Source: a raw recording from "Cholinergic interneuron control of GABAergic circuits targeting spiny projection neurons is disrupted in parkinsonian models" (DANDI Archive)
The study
The authors ask how striatal cholinergic interneurons, which release acetylcholine, act on the GABAergic circuits that regulate spiny projection neurons, in healthy mice and in mouse models of Parkinson's disease. Part of the work images acetylcholine in brain slices.

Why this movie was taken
It is one of many repeated trials collected to compare electrically evoked acetylcholine release in control and Parkinson's-model mice; it was not chosen for what it shows. This is a control male C57BL/6 mouse (mouse 1, slice 3, field 1, trial 2), in a 280 µm sagittal slice. Two-photon imaging (920 nm) of GRAB-ACh3.0, a membrane sensor that brightens when it binds extracellular acetylcholine. Left: fluorescence, fixed contrast. Right: dF/F against the 3 s before the pulse, black -20%, white +150%. The field is a disc 50 µm across (0.13 µm raw pixels, enlarged 3x); corners and central dot are unscanned. 240 frames cover 0 to 12.28 s, about 51 ms apart. One electrical pulse is logged at 4.95 s, from a bipolar electrode outside the field. Frames are smoothed in space and over 3 frames in time; fine flicker is photon noise. Motion and bleaching are uncorrected. No drug is named in the caption. The view may be rotated or mirrored.

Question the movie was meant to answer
Does the sensor signal change around a single electrical pulse in control striatum, and if so when, where and for how long?

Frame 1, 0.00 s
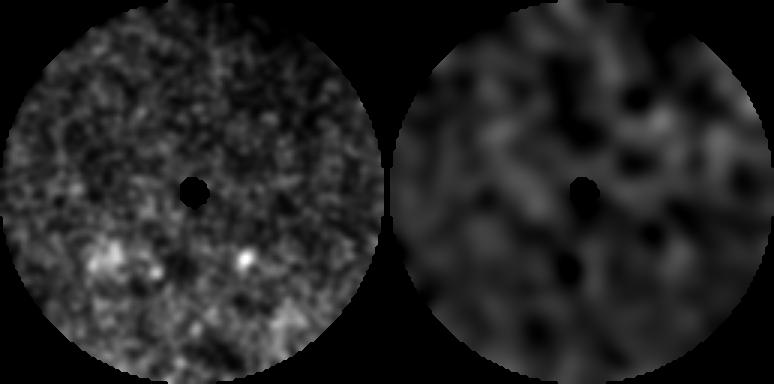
This patch of striatal neuropil is at rest, about 5 s before the pulse, with no organised acetylcholine release visible. Its main acetylcholine source is the cholinergic interneurons: only a small fraction of striatal neurons, but with axons so dense that a 50 µm field probably holds many release sites even without a cell body. In slices these cells fire spontaneously at roughly 3-10 Hz (PMC8878708). Acetylcholinesterase limits the ambient level and the lifetime of what they release, but modelling suggests that diffusion dominates within a few micrometres and milliseconds of a release site, and that clearance farther away takes hundreds of milliseconds (PMC8878708). GRAB-ACh3.0, built on a muscarinic M3 receptor scaffold, sits in cell membranes and brightens on binding acetylcholine; its reported off time in slices is about 0.9-3.7 s (PMC9363114), so it can outlast a brief transmitter pulse. The pulse should fire cholinergic axons directly and synchronously, testing how much they release and how fast it is cleared. It will also excite other fibres, including glutamate and dopamine axons.

For now the sensor is dim and uneven, stronger on one side of the field with a few bright spots. These probably reflect membrane density, expression or trapped protein rather than release sites, since they do not stand out in dF/F. The dF/F map shows only weak patches near baseline, consistent with photon noise. Tonic acetylcholine could still be present, because dF/F hides any steady level.

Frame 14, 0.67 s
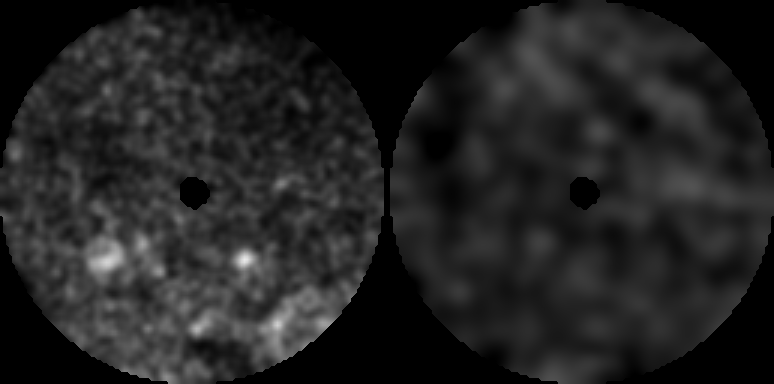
The neuropil as a whole stays at rest, but one small site in its dimmer half stands out. Over a thin process a few micrometres long, the sensor sits about 20-30% above the rest of the field from roughly 0.3 to 0.7 s, and the process brightens in the fluorescence too. That is the strongest dF/F patch in the field for much of this stretch, and it lasts longer than the three-frame smoothing alone would give. A small local release from a few cholinergic varicosities could do this; so could a slight focus shift that brings the process into the plane, so I would call it a candidate only.

The other dF/F patches are weak and mostly change place between frames. Across the field the sensor averages only about 4-7% above its later reference, a low level shared by all parts, which suits early bleaching or settling better than release.

If cholinergic interneurons are firing here, as they usually do in slices, their spikes are probably too poorly synchronised to lift the sensor visibly across the field. They could also be quiet; this trial cannot tell us which.

The brightest sensor spots hold their position and stay near baseline in dF/F, as places rich in membrane sensor or holding trapped protein would. Dark hollows beside them also persist, probably cell bodies or axon bundles that exclude the sensor.

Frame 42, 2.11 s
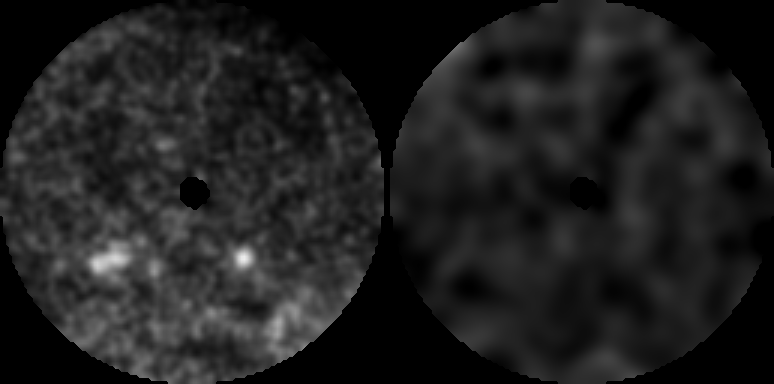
The neuropil remains at rest, with no field-wide acetylcholine release. The patch over the thin process in the dim half fades gradually, from roughly 20% above its surroundings to none by about 1.7 s. So slow a fade is not what single-frame photon noise gives; sensor unbinding after a small release, or a slow focus change at that process, would both fit. Most other dF/F patches change shape and place within a few frames and do not build or spread.

The dF/F reference covers only about 1.95 to 4.95 s, and over this interval the whole field settles from about 4% above that reference to zero. Average acetylcholine occupancy could be falling slightly, but early bleaching at the start of scanning is simpler, because the decline is shared across the field and other control fields also begin several percent high. After that the level is steady, as expected if any tonic release by cholinergic interneurons is balanced by clearance, but an absence of release would look the same. The bright sensor deposits stay in place, so the slice is stable enough for a synchronous evoked rise to stand out.

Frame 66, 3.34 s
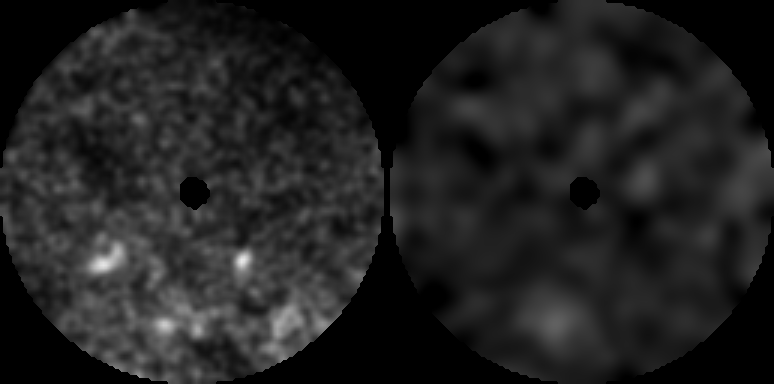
The neuropil is still at rest, with no field-wide rise in acetylcholine, and this stretch lies within the reference period, so values near zero are partly built in. Most dF/F patches are again gone by the next sampled moment.

The one possible exception comes at 3.34 s, when a patch several micrometres wide brightens modestly near the edge of the sensor-rich half, while small spots there also brighten in the fluorescence. Noise should be lower where the sensor is more abundant, so this is a slightly better candidate for spontaneous release from a few cholinergic varicosities than the earlier flicker in the dim half. It was absent about 200 ms before, however, and smoothing can turn a few extra photons, or a brief shift of bright membrane, into such a patch. Real release should fade over several frames as acetylcholine is cleared and the sensor unbinds; until that is seen, I would not count it as an event.

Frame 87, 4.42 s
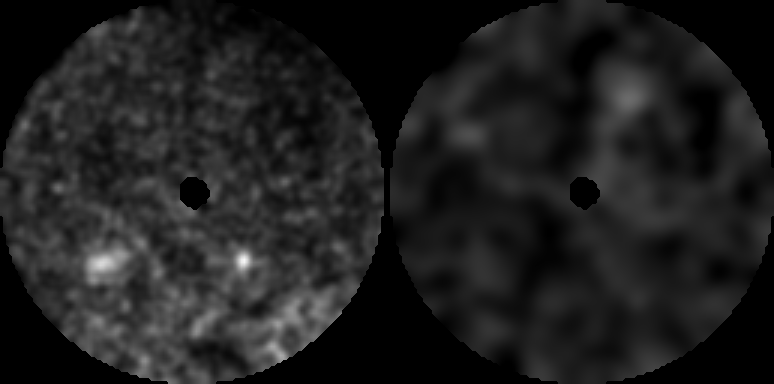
The neuropil is still at rest about half a second before the pulse, and no acetylcholine release rises above the noise. The candidate patch at 3.34 s now looks unlikely to be release, because it had essentially gone about 150 ms later. In other work, this sensor takes hundreds of milliseconds or longer to release acetylcholine, so a real event should have faded more gradually, even if acetylcholinesterase removed the transmitter at once. Loss that fast fits a photon excess stretched by the temporal smoothing, or a slight shift of bright membrane.

A similar patch appears at 4.42 s in the sensor-poor half, where noise is greatest. It was absent about 200 ms earlier, so it earns no more weight yet.

Any ongoing release by cholinergic interneurons is therefore either steady and hidden in the baseline or too small and scattered to resolve. With no rising trend before stimulation, a prompt, field-wide increase after 4.95 s could reasonably be attributed to the pulse.

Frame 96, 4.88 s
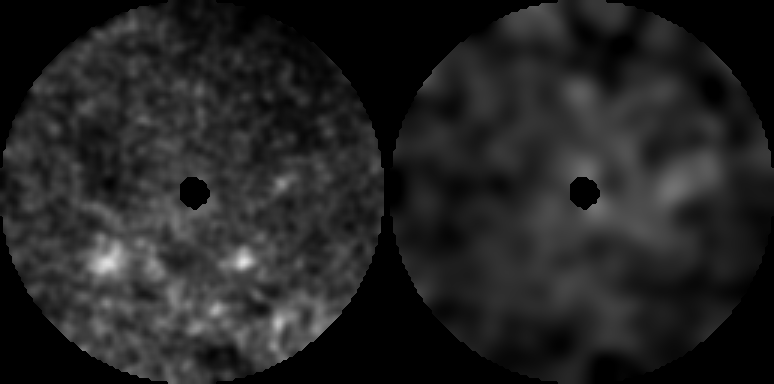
The neuropil stays at rest until about 4.83 s, then acetylcholine may begin to rise at the very end of the interval. The 4.42 s patch in the sensor-poor half shifted by a few micrometres as it faded and was gone by 4.62 s. That is little longer than the smoothing window, so it still fits noise better than release from one fixed site.

At 4.88 s the sensor brightens modestly across much of the middle of the field, more broadly than earlier flicker. This precedes the logged pulse by 70 ms, but three-frame smoothing mixes in the next frame, whose scan probably spans the pulse. The likeliest reading is therefore the first trace of evoked release from many cholinergic varicosities, smeared backwards in time, not activity anticipating the stimulus. A chance photon excess or spontaneous release remains possible; a stronger, sustained rise in the next frames would favour evoked release. The hot spots within it need not mark release sites.

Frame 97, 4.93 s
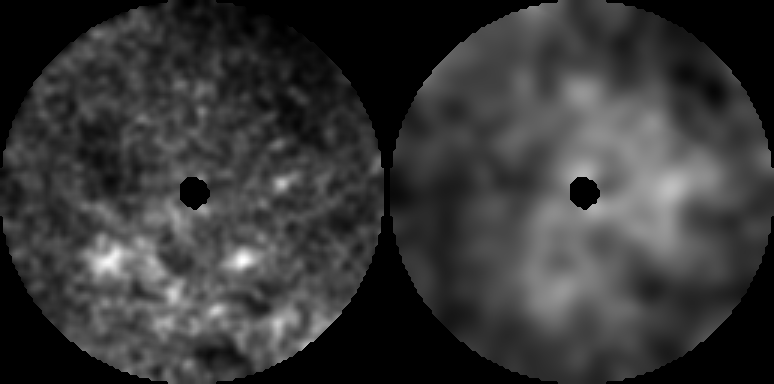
Acetylcholine is now rising through much of the neuropil, so the faint increase at 4.88 s was the leading edge of a response, probably evoked release blurred backwards by smoothing, rather than a chance photon excess. The sensor averages about 30% above baseline, with half or more across the middle and toward one side, while the margins lag near 15%. The pulse most likely fired many cholinergic axons almost together, releasing acetylcholine faster than it could be cleared. Glutamate fibres could also have recruited interneurons, but this frame rate cannot separate the two.

The centre leads the rim all the way round, and control fields from other mice show the same order, so it comes from when each part of the disc is scanned relative to the pulse, not from acetylcholine spreading outward. Unevenness on top of that could reflect varicosity density or local clearance. One small bright process in the dimmer half already more than doubles, suggesting accessible surface sensor close to release. The largest bright deposit rises about 30%, much like the field around it, so at least part of its sensor is on membrane that acetylcholine can reach.

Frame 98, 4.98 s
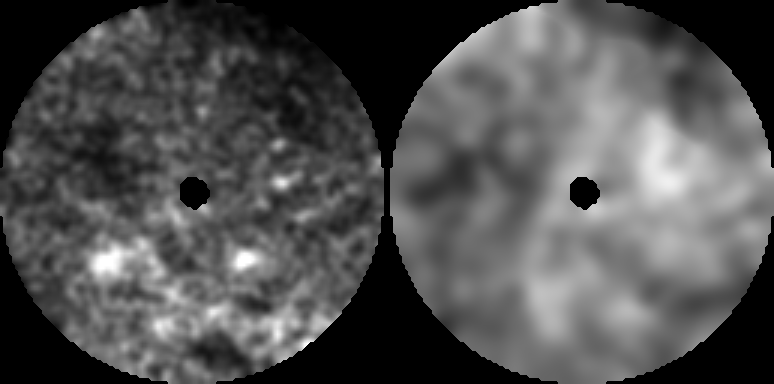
Acetylcholine occupancy of the sensor keeps climbing and now involves nearly the whole neuropil, averaging about 65% above baseline, with half the field between roughly 50 and 80%. Because the margins that lagged have largely joined within one frame, many cholinergic varicosities probably released together, rather than one site feeding the field. The continued climb need not mean continued release: one pulse should empty vesicles within milliseconds, so sensor binding, local diffusion, scan timing and the three-frame smoothing probably account for most of it.

The strongest response, above 100%, is centred on the small responsive process noted at 4.93 s, whose fluorescence has nearly tripled, and extends several micrometres around it. Dense varicosities or accessible membrane could explain it, but its changing outline is partly noise, so I would not read it as transmitter spreading. Weaker responses persist near the sensor-poor edge and beside a dark hollow on the opposite side, where sparse sensor, non-responsive background or fewer release sites could each reduce dF/F.

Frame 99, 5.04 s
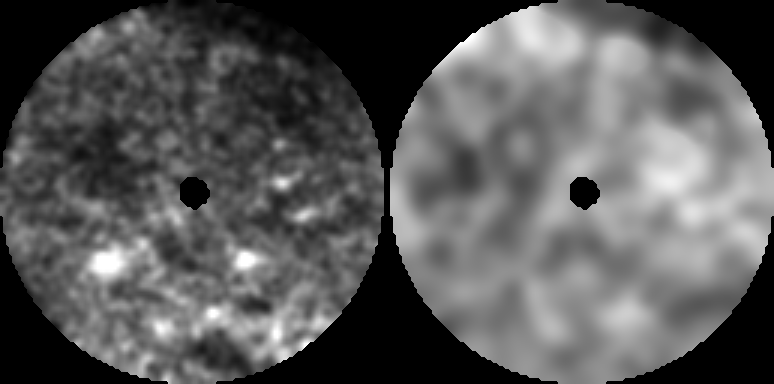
Acetylcholine occupancy of the sensor reaches its peak about 90 ms after the pulse, averaging about 74% above baseline, with half the neuropil between 60 and 88%. The centre has stopped rising, and the last gains come from the rim all the way round, which catches up from about 53 to 72%; that is the tail of the scan-timing lag, not late arrival of acetylcholine. The smoothing window should now lie almost entirely after the pulse, so this is a fairer measure of the response than the climb before it. Release itself is probably already over, while sensor that has bound acetylcholine stays bright.

The strongly responding patch keeps its place over the small responsive process but changes outline, and a second small spot about 6 µm away brightens in both fluorescence and dF/F, more than doubling. Locally dense varicosities or accessible membrane could explain both, although overlapping smoothing windows make this weak evidence for fixed release sites. The neuropil beside the dark hollow still responds least, about half the field average, so its weaker signal is not merely a one-frame lag.

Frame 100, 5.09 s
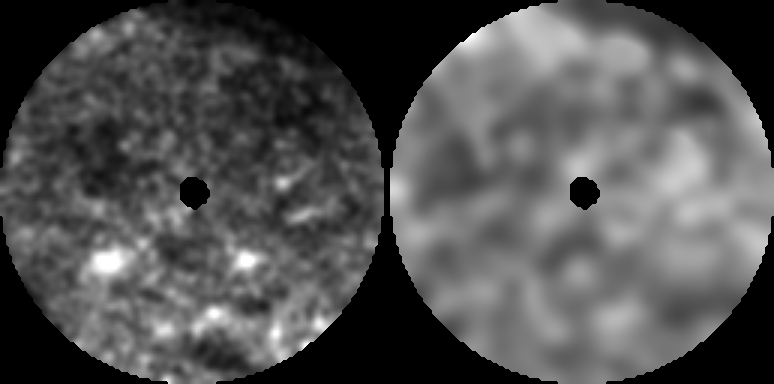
Acetylcholine occupancy of the sensor is already falling about 140 ms after the pulse. The field average drops from about 74 to 65% above baseline, and centre, rim and every quarter of the field fall together, so this is decay rather than flicker. Half of the neuropil now sits between roughly 50 and 75%. The strong patch over the small responsive process has shrunk and dimmed, and its neighbour has softened too.

A decline this prompt, after so short a peak, fits a brief release that is over, with acetylcholine diffusing away and being broken down by acetylcholinesterase while the sensor unbinds. The brightest patches could fade more because they were briefly inflated by photon noise, so I would not infer faster clearance there.

The neuropil beside the dark hollow and a patch near the sensor-poor rim remain weak responders, which suggests a local difference in sensor, background or release rather than delayed arrival of acetylcholine.

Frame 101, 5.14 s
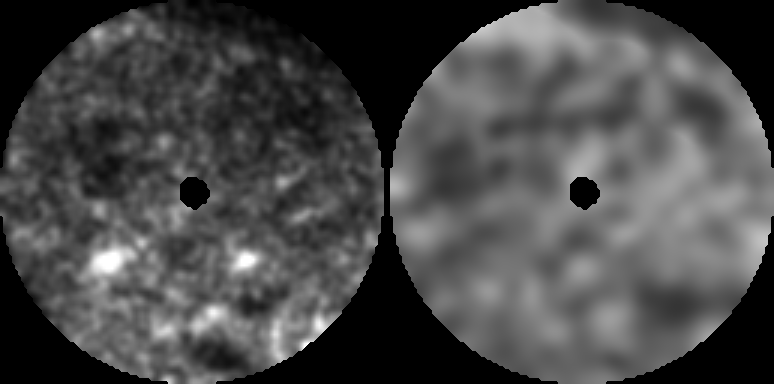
Acetylcholine occupancy of the sensor is clearly declining about 190 ms after the pulse. The field average is down to about 54% above baseline, more than a quarter below its peak, and half the neuropil lies between roughly 43 and 65%. The two small responsive spots have dimmed further in fluorescence, and the elevated rim has softened.

What sets this rate is not visible here. Slow sensor unbinding is one candidate, but lingering acetylcholine probably matters too: in other striatal slices, a drug that inhibits acetylcholinesterase prolongs this sensor's evoked signal and triples its area (PMC13449880). A low band has appeared between the weakly responding hollow and the sensor-poor half, but one frame cannot distinguish faster local clearance from photon noise. The neuropil around that hollow stays weakest. The largest deposit remains about half again as bright as before the pulse, matching the field, so much of its sensor must be within reach of acetylcholine.

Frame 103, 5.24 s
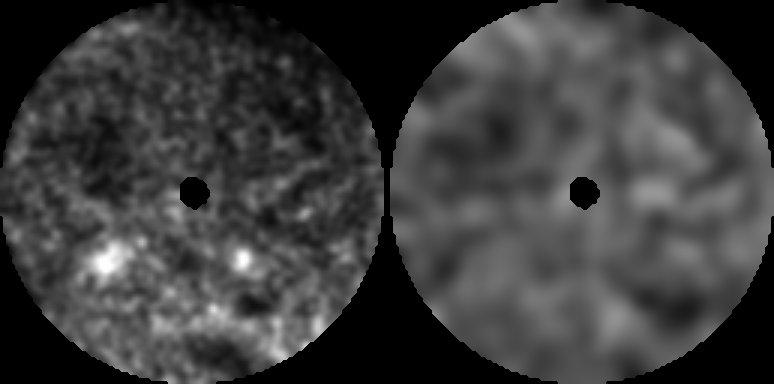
Acetylcholine occupancy of the sensor keeps falling across the field and has halved from its peak by about 290 ms after the pulse. The average is about 37% above baseline, with half the neuropil between roughly 29 and 46%, and the bright membrane near the sensor-rich rim has dimmed in fluorescence too. Such a shared decline fits a single brief release, with little new acetylcholine replacing what is cleared. Sensor unbinding and lingering low acetylcholine could each set the rate.

The low band seen at 5.14 s has broken up, so it was probably noise rather than faster local clearance. Between the centre and the sensor-poor side, a few patches several micrometres wide stay higher through all three frames. Denser varicosities or slower clearance could explain them, but sparse sensor and overlapping smoothing windows keep this weak. The neuropil around the large dark hollow still responds little. The lowest patch lies over bright membrane near the sensor-rich rim, which has already fallen to about baseline; since sensor is plentiful there, much of that bright signal may be unresponsive, or few varicosities may be near.

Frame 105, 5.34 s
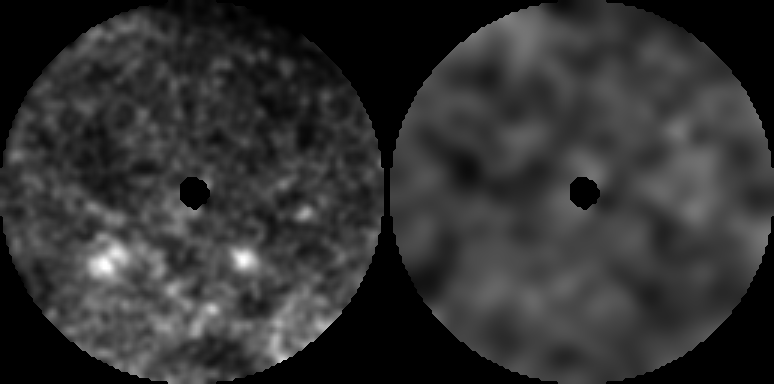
Acetylcholine occupancy of the sensor keeps falling across the field about 390 ms after the pulse. The neuropil now averages about 24% above baseline, mostly 10-40% and well under half the peak, with no second rise to suggest renewed synchronous release by cholinergic interneurons. Sensor-rich and sensor-poor neuropil fall on the same course, so the decay does not depend on how much sensor the membrane carries, as expected if the transmitter is being cleared and the sensor is unbinding throughout.

The sensor has lost half its signal within about 200 ms of the peak. The 3.34 s candidate lost about nine tenths of its signal in some 150 ms, clearly faster than this field-wide response, so a photon excess or slight movement remains likelier than release there.

The patches between the centre and the sensor-poor side have dimmed and partly merged, leaving only a slight local excess. The low patch over bright membrane near the sensor-rich rim now stands out less, mainly because its surroundings have fallen toward it, not because acetylcholine arrived late.

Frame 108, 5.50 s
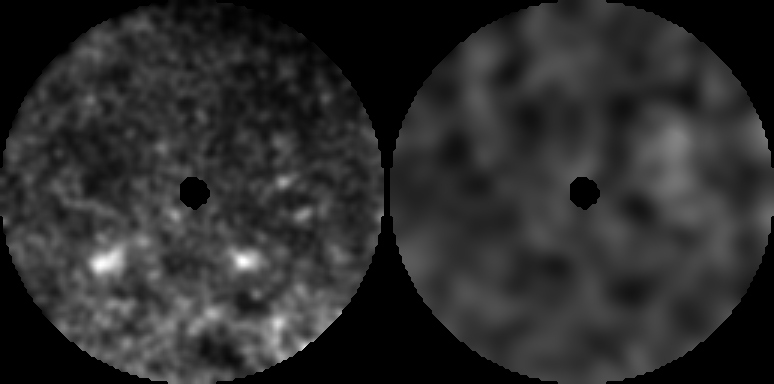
Acetylcholine occupancy of the sensor is still falling across most of the neuropil about 550 ms after the pulse, but more slowly, and the average is now about 17% above baseline. This flattening tail fits one brief release, with clearance and sensor unbinding running to their end. Low residual acetylcholine from tonic firing could also hold the signal up.

One region several micrometres wide, between the centre and the sensor-poor rim, does more than resist the decline: it rebounds, from about 27% above baseline at 5.34 s to about 50% at 5.50 s, while the field falls around it. The small responsive process within it brightens again, from about 40 to 80% above its resting fluorescence, and the second spot about 6 µm away rises slightly. A late release from a few cholinergic varicosities would do this at one site without lifting the whole field. A slight focus shift could too, although the largest deposit keeps its place; sparse sensor makes photon noise a weaker third possibility, since the rise lasts several frames and both panels show it. A thin, probably neuritic process near the largest deposit also stands out more now, without a matching dF/F rise.

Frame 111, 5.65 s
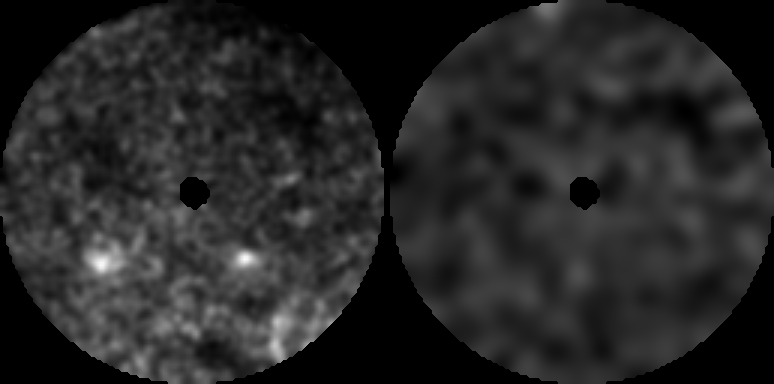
Acetylcholine occupancy of the sensor is settling toward its resting level about 700 ms after the pulse, with the neuropil averaging only about 9% above baseline and most of it between roughly 0 and 20%. The sensor has probably shed most of its bound acetylcholine; tonic release could still contribute to what remains.

The region that rebounded has sunk back into its surroundings within about 150 ms. That is quicker than the field-wide decay, so if it was a small late release its acetylcholine cleared fast, and a brief movement of bright membrane remains as likely. The two small responsive spots have not fully settled: the process within that region is still about a quarter above its resting fluorescence and its neighbour about half, which keeps slow local clearance or continuing small releases possible there.

A band beside it, where the sensor is dimmest, dips to or below baseline, probably from few photons rather than real acetylcholine depletion. The thin process near the largest deposit has faded and the deposit has changed shape slightly, which hints at a small focus shift.

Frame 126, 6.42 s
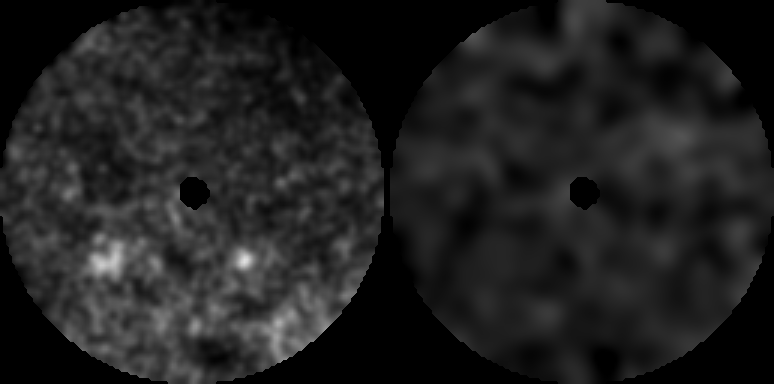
Acetylcholine occupancy of the sensor has returned close to its resting level by about 1.5 s after the pulse. The neuropil averages about 2% above baseline by 6.1 s and 1% at 6.42 s, with no second field-wide rise. The visible response therefore lasted about a second, and its fall follows roughly one exponential with a time constant near 0.25 s. That is faster than the 0.9-3.7 s off time reported for this sensor in slices (PMC9363114), so unbinding need not be as slow here as that work suggests, and how far clearance or unbinding sets the tail stays open. Return to baseline also suggests that any tonic release is back near its earlier average, though a brief pause in cholinergic firing would be hidden beneath the decay.

The small responsive process between the centre and the sensor-poor rim stays about 15-20% above its surroundings through this interval, while its neighbouring spot has settled by about 5.8 s. Slow clearance or repeated small releases could hold it up, but so could a slight focus shift that leaves the process nearer the plane. The deep dip nearby at 6.17 s largely refills within 100 ms, so it is probably photon noise rather than acetylcholine depletion.

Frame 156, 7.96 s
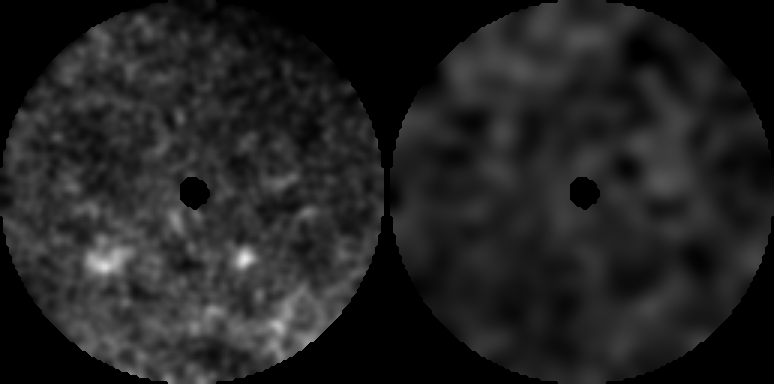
The neuropil stays near its resting acetylcholine level from about 1.5 to 3 s after the pulse, with no second synchronous release and no field-wide dip. Its average drifts only from about 1 to 4-5% above baseline. In slices, cholinergic interneurons pause for about 0.6 s after even one thalamically evoked spike (PMC12187130); a pause that short would fall within the decay just seen, so the lack of an undershoot here argues only against a much longer one, or means that too little tonic acetylcholine reaches the sensor for a pause to show.

The strongest patch, near the rim, reaches about 40% above baseline at 7.45 s, is nearly gone by 7.65 s, and then returns in the same place at 7.76-7.81 s at about 30%, with matching fluorescence. Recurrence at one site makes small releases from a few cholinergic varicosities somewhat more credible than chance, though local movement of membrane could also repeat. The small responsive process between the centre and the sensor-poor rim is still raised by roughly 10-20%, now about 3 s after the pulse. That is late for evoked acetylcholine, so a slight focus change or small spontaneous releases are likelier there.

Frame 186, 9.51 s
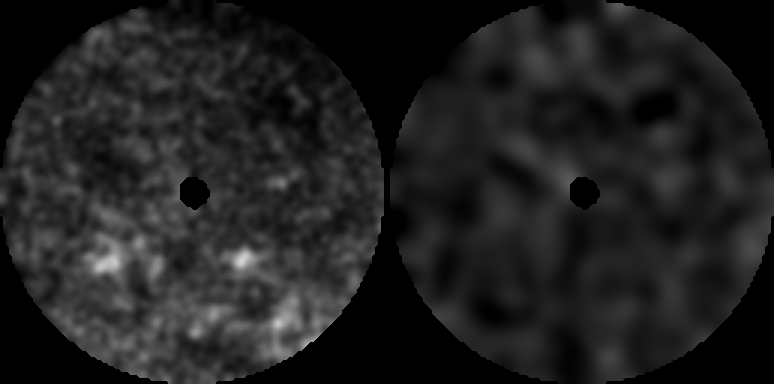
The neuropil shows no second synchronous release from about 3 to 4.6 s after the pulse, but its average level wanders slightly. The sensor sits about 4% above baseline at the start, reaches about 7% near 8.5 s and is back at zero by 9.5 s. So slow and small a swell is unlike evoked release, and the sensor-rich quarter holding the largest deposit hardly shares it. A gentle change in tonic acetylcholine is possible, but a small focus drift would look much the same, so I would not assign it to the cholinergic axons. They show no delayed synchronous discharge.

The small responsive process between the centre and the sensor-poor rim stays about 10-20% above the rest of the field for most of the interval, in a fixed place, so this excess is not simply photon noise; repeated small releases or a slightly changed focus both remain open. The deep dips at 8.22 and 9.51 s lie several micrometres away in the dimmest sensor and look like low-photon noise. The largest deposit and the dark hollows keep their places, arguing against a large focus shift.

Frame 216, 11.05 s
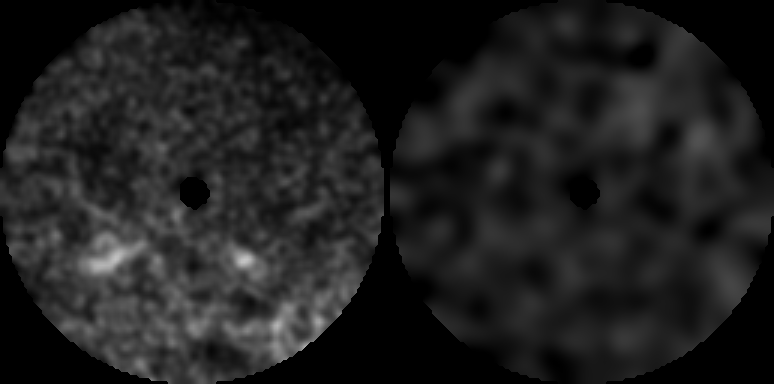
The neuropil stays at its resting acetylcholine level from about 4.6 to 6.1 s after the pulse, with no second field-wide release and no sustained dip. Its average stays within about 1-2% of baseline, so membrane sensor and average occupancy seem steady.

One patch several micrometres wide, between the centre and the rim beside the sensor-poor half, deserves attention because it sits on the same small process that responded most to the pulse. It climbs to roughly 30-45% above baseline around 9.9-10.0 s, is still about 30% beside the same place at 10.28 s, and has faded by 10.53 s; the process brightens in fluorescence too. Return to one responsive site over several frames makes a small spontaneous release from its varicosities a fair possibility. A slight focus shift is the main alternative, because a bright thin process in a dim surround would give the same picture. Deep dips of similar width nearby at 10.79 s largely refill by 11.05 s and are probably photon noise. The largest deposit alternates between compact and elongated outlines, which again points to small focus changes.

